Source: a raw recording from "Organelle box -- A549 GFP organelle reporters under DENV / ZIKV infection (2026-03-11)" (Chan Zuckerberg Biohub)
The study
Live A549 human lung adenocarcinoma cells, each well carrying one GFP-tagged organelle marker, were imaged in 3D every 6 h on a spinning-disk confocal, in two uninfected wells, a Dengue-virus well and a Zika-virus well. With this marker there are 9 Zika fields (well D2), 9 Dengue fields (C2) and 17 uninfected fields (A2, B2).

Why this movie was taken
It is one field of the Zika well, part of a systematic collection and not chosen for what it shows, so it may be uneventful. Left: GFP-tagged LAMP1, a marker for lysosomes, as the archive's maximum projection, which may not span the cells' whole depth; gamma 0.7, fixed contrast, brightest parts can saturate. Right: label-free phase, one plane, reconstructed from brightfield. 0.353 µm per pixel. Four frames, at 0, 6, 12 and 18 h after the first; filming began a few hours after virus was added, dose not given. No channel reports which cells are infected. Cells can move, divide or detach unseen between frames. No correction for bleaching, drift or focus was added. Fields of one well may overlap and are not independent replicates.

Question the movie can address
Do the LAMP1 signal, cell shape or cell cover change over 18 h in a Zika-exposed well, and does any change differ from uninfected wells?

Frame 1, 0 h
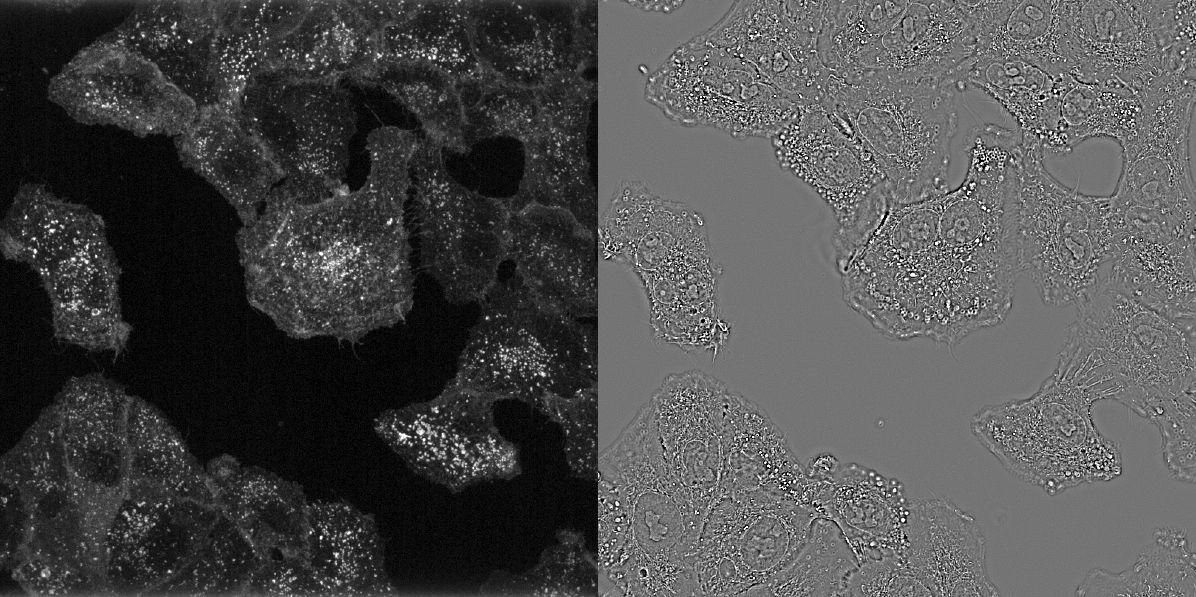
These A549 cells are epithelial-like lung carcinoma cells growing as flat islands with open substrate between them. LAMP1 is a glycosylated membrane protein that reaches late endosomes and lysosomes from the Golgi, partly by way of the cell surface. Lysosomes digest endocytosed and autophagic cargo, and motors carry them along microtubules between the cell centre and periphery. From other work, Zika enters by endocytosis, fuses in acidifying endosomes and replicates on remodelled ER, so infection could alter lysosome number, size or position, and later kill cells. The series asks whether any of this becomes visible.

The cells now look healthy and attached: they are well spread, with clear nuclei and nucleoli, and widespread rounding or blebbing is absent. Their lysosomes are mostly discrete puncta. In the large central cell, which appears binucleate, they gather near the nuclei, while LAMP1 also outlines the cell surface and the fine projections facing its neighbour. The cell across the gap instead holds larger, brighter puncta throughout its cytoplasm and shows little surface signal. Such differences probably reflect uneven marker expression or lysosomal load; they cannot identify infected cells. With virus already present for some hours, this is a starting reference, not an uninfected baseline.

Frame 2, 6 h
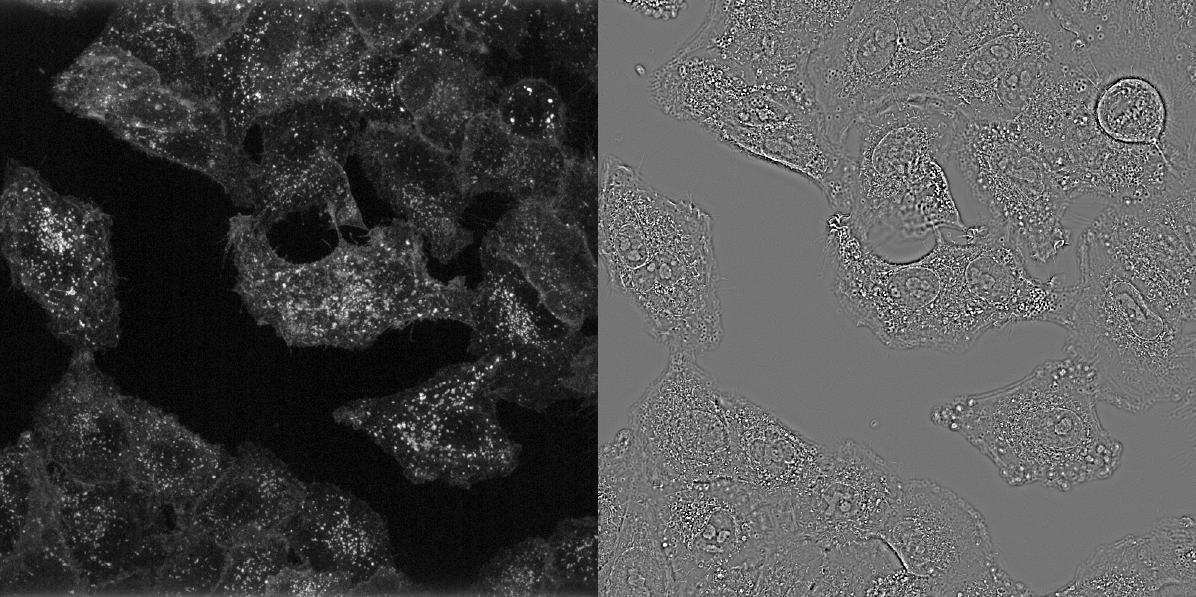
The cells are still motile and rearranging their contacts, with no widespread loss of attachment. The binucleate cell has withdrawn its upward arm and extended sideways toward the island on its right, while an opening has appeared between it and the cell above, crossed by a LAMP1-bearing tether and thinner strands that are probably membrane left as the contact pulled apart. Its lysosomes are now spread more evenly through the cytoplasm, perhaps carried outward along microtubules as the cell changed shape, although a thinner or thicker cell would also alter the projection. The cell at the left edge does the opposite: it has spread into contact with the lower island, and its once scattered lysosomes have gathered into a dense cluster, so no common cue is evident. The cell across the gap keeps its large lysosomes and has drawn in the fringe it shared with its neighbour, but still reaches it at one corner.

In the upper right island one cell has rounded up to about 24 µm across, with a smooth outline and chromosome-like dense material inside; its bright LAMP1 bodies lie around a dark centre. This is probably mitosis, in which the spindle region excludes lysosomes, rather than death, since there is no blebbing. None of this is specific to Zika.

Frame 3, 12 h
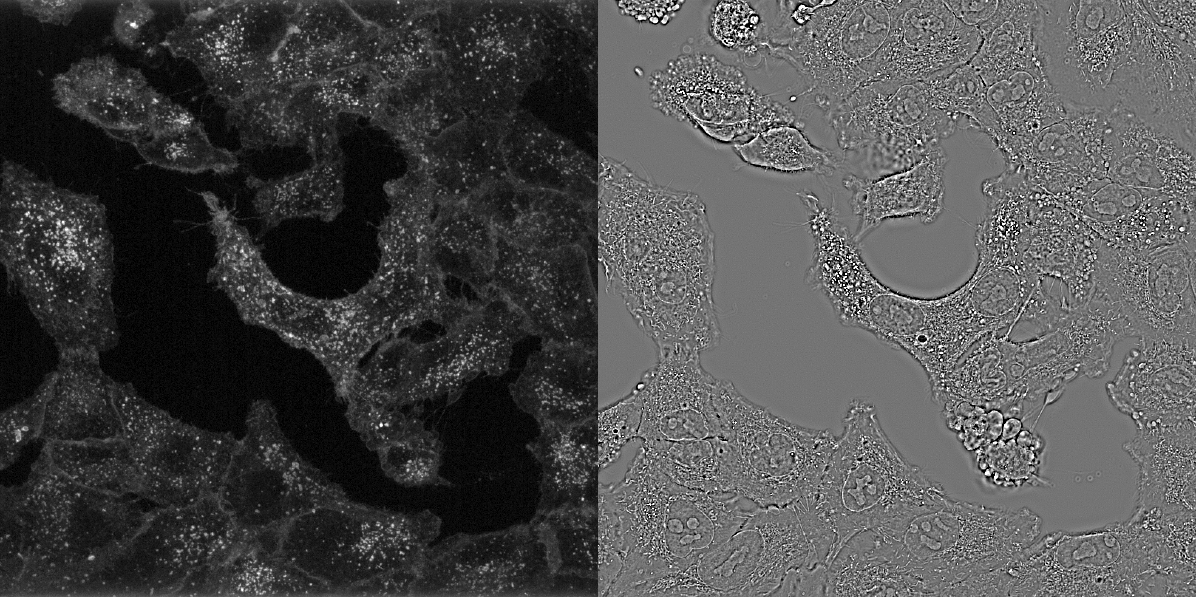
The sheet keeps remodelling, and two cells show changes that could mean death. In the gap below the binucleate cell, one cell has contracted and pushed out large, rounded blebs, some about 6 µm across; faint LAMP1 outlines them, and its lysosomes sit in two lobes with blebs between. It may be the cell that carried the large lysosomes, though six hours without images leaves its identity uncertain. Blebbing occurs when actomyosin contraction forces membrane off the cortex, as in apoptosis, but cells also bleb reversibly and late in mitosis, and two lobes would fit a division. At the upper left edge, a cleft has cut a pair of cells off from the island, and a rounded, granular body with weak LAMP1 lies behind them, perhaps a cell that let go there. Zika can kill A549 cells, but uninfected cultures also lose cells, so two cells cannot be tied to the virus.

The binucleate cell is stretched into an arc around the enlarged opening, now about 1,450 µm², its smooth concave edge suggesting tension, and its puncta remain dispersed. The rounded cell in the upper right island is gone, leaving no corpse, and only thin or flat cells lie around its site; completed mitosis is likely, but no daughter pair can be identified and detachment is not excluded. The lower island has advanced into open substrate.

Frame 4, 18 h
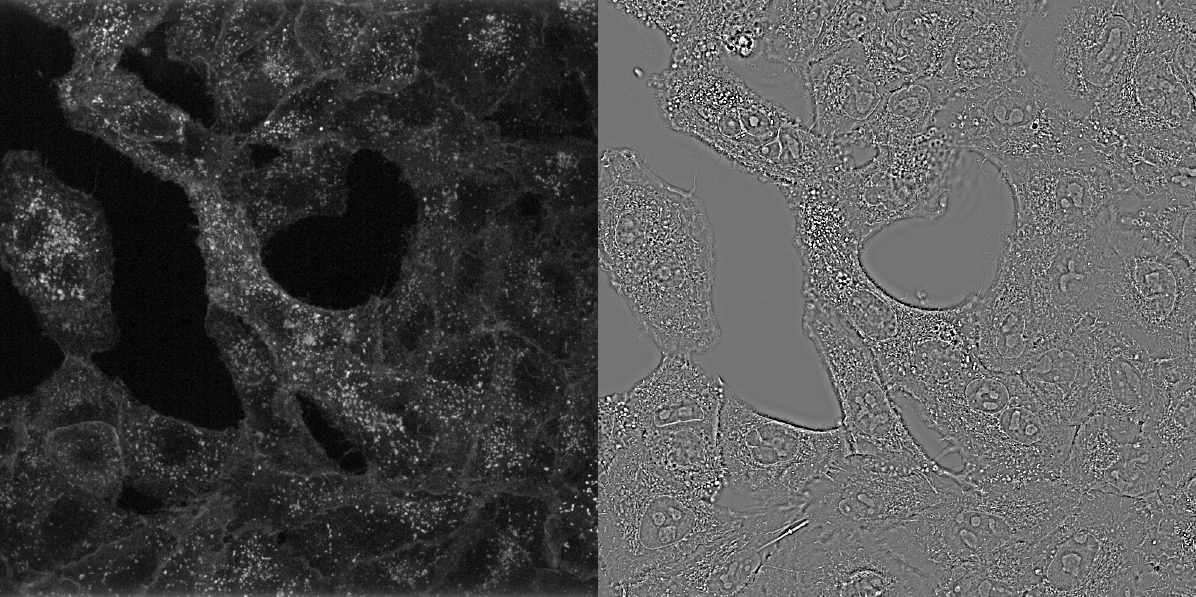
The cells are closing the sheet rather than being lost from it. The lower island and the cells below the arc-shaped cell have spread into the gap and met, leaving a narrow slit there crossed by a few LAMP1-bearing strands; the wider channel between the arc and the left-edge cell stays open. The arc's left arm now joins the cell pair above it, and that pair has been reconnected to the island. Spreading and migration probably account for most of this cover, with some division possible. The upper opening has not closed: it has widened slightly, to about 1,700 µm², and keeps its smooth, concave lower rim.

Where the cell was blebbing, flat cells with clear nuclei now lie and no corpse remains. Two similar nuclei lie side by side there, about 14 µm apart, beside a cluster of LAMP1 puncta, as a recent division could leave them; recovery, or detachment followed by cover from neighbours, would look much the same. At the upper left edge, a smaller granular body about 10 µm across remains, probably a dying cell or its debris.

Lysosomes are still discrete puncta, clustered in some cells and scattered in others, with no shared shift in position. The brightest ones have dimmed gradually across the field, by about a quarter since the start; bleaching or flatter cells could do this without any change in lysosomes. Over 18 h this field shows no clear cytopathic effect, but low infection or a late response could explain that: in other A549 cultures given a high Zika dose, rounding began only about 24 h after infection, and later at lower doses (PMC9431523).

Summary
A549 cells keep remodelling their islands by adhesion, traction and division, while LAMP1-bearing lysosomes are probably repositioned along microtubules as the cells change shape. At 0 h, well-spread cells carried discrete lysosomes, clustered near the nuclei of the large central cell but larger and widely distributed in a cell across the gap. By 6 h, the central cell had changed shape and its lysosomes were more dispersed, whereas those of the left-edge cell had clustered as it met the lower island; an opening crossed by LAMP1-bearing strands separated the central cell from its neighbour above. A rounded cell with chromosome-like material was probably in mitosis; it had gone by 12 h without leaving a corpse. At 12 h, one cell was blebbing in the gap, and at the upper left a cell pair was cut off from its island, with a rounded, granular body behind it. By 18 h, spreading cells had joined across part of the gap, the pair was reconnected, the blebbing cell's site held flat cells, and a smaller granular body remained at the upper left. Most lysosomes were still discrete puncta, with no shared shift in position but a gradual dimming of the brightest.

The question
The movie answers this partly. Cell cover rises from about 70% to 85-90% of the field, and individual cells change shape in every interval. LAMP1 position changes within particular cells, in opposite directions, with no consistent change across the field. The brightest LAMP1 signal within cells falls by about a quarter over 18 h. Four uninfected fields, from both control wells, show the same dimming (18-40%) and mostly rising cover (one hardly changes); mitotic rounding, smooth-rimmed openings and rounded, granular bodies also occur among them. A second Zika field behaves alike. The dimming is therefore not a Zika effect; bleaching, focus or flatter cells may cause it. Nothing here sets this Zika field apart, but these few fields from one Zika well and two control wells, with infected cells unidentified, cannot exclude a small or late effect. In other A549 cultures given a high dose, Zika damage began only about 24 h after infection (PMC9431523). Infection staining, replicate wells and longer filming are needed.

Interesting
1. The central cell's two nuclei move apart, from about 16 µm at 0 h to 24 µm at 6 h and 36 µm at 12 h. Stretching may separate nuclei in one binucleate cell, since no LAMP1 border is seen between them, or these may be two closely apposed cells. Confidence in the separation is moderate. Membrane and nuclear labels, filmed every few minutes, would distinguish them.

2. The upper opening keeps a smooth, concave rim and widens, from about 1,450 µm² at 12 h to 1,700 µm² at 18 h, while the gap below partly closes. In other epithelia, concave edges move by purse-string contraction and convex edges by crawling (PMC12527913); a contractile cable should shrink the hole, so here neighbours may be pulling the rim outward. The geometry is clear, the mechanism a guess. Image actin and myosin, then cut the rim with a laser and measure recoil.

3. The left-edge cell's lysosomes cluster between 0 and 6 h (the densest fifth of the cell rises from 40% to 50% of the puncta signal) and stay clustered to 18 h, while the reshaping central cell's disperse (45% to 35%, still 36% at 12 h). Lysosome position may follow motility or nutrient state; nutrient withdrawal draws lysosomes toward the nucleus (PMC9452499), but neighbours share one medium here. Confidence is low, from two cells. Track many cells for speed and lysosome position, then perturb kinesin, dynein or nutrients.

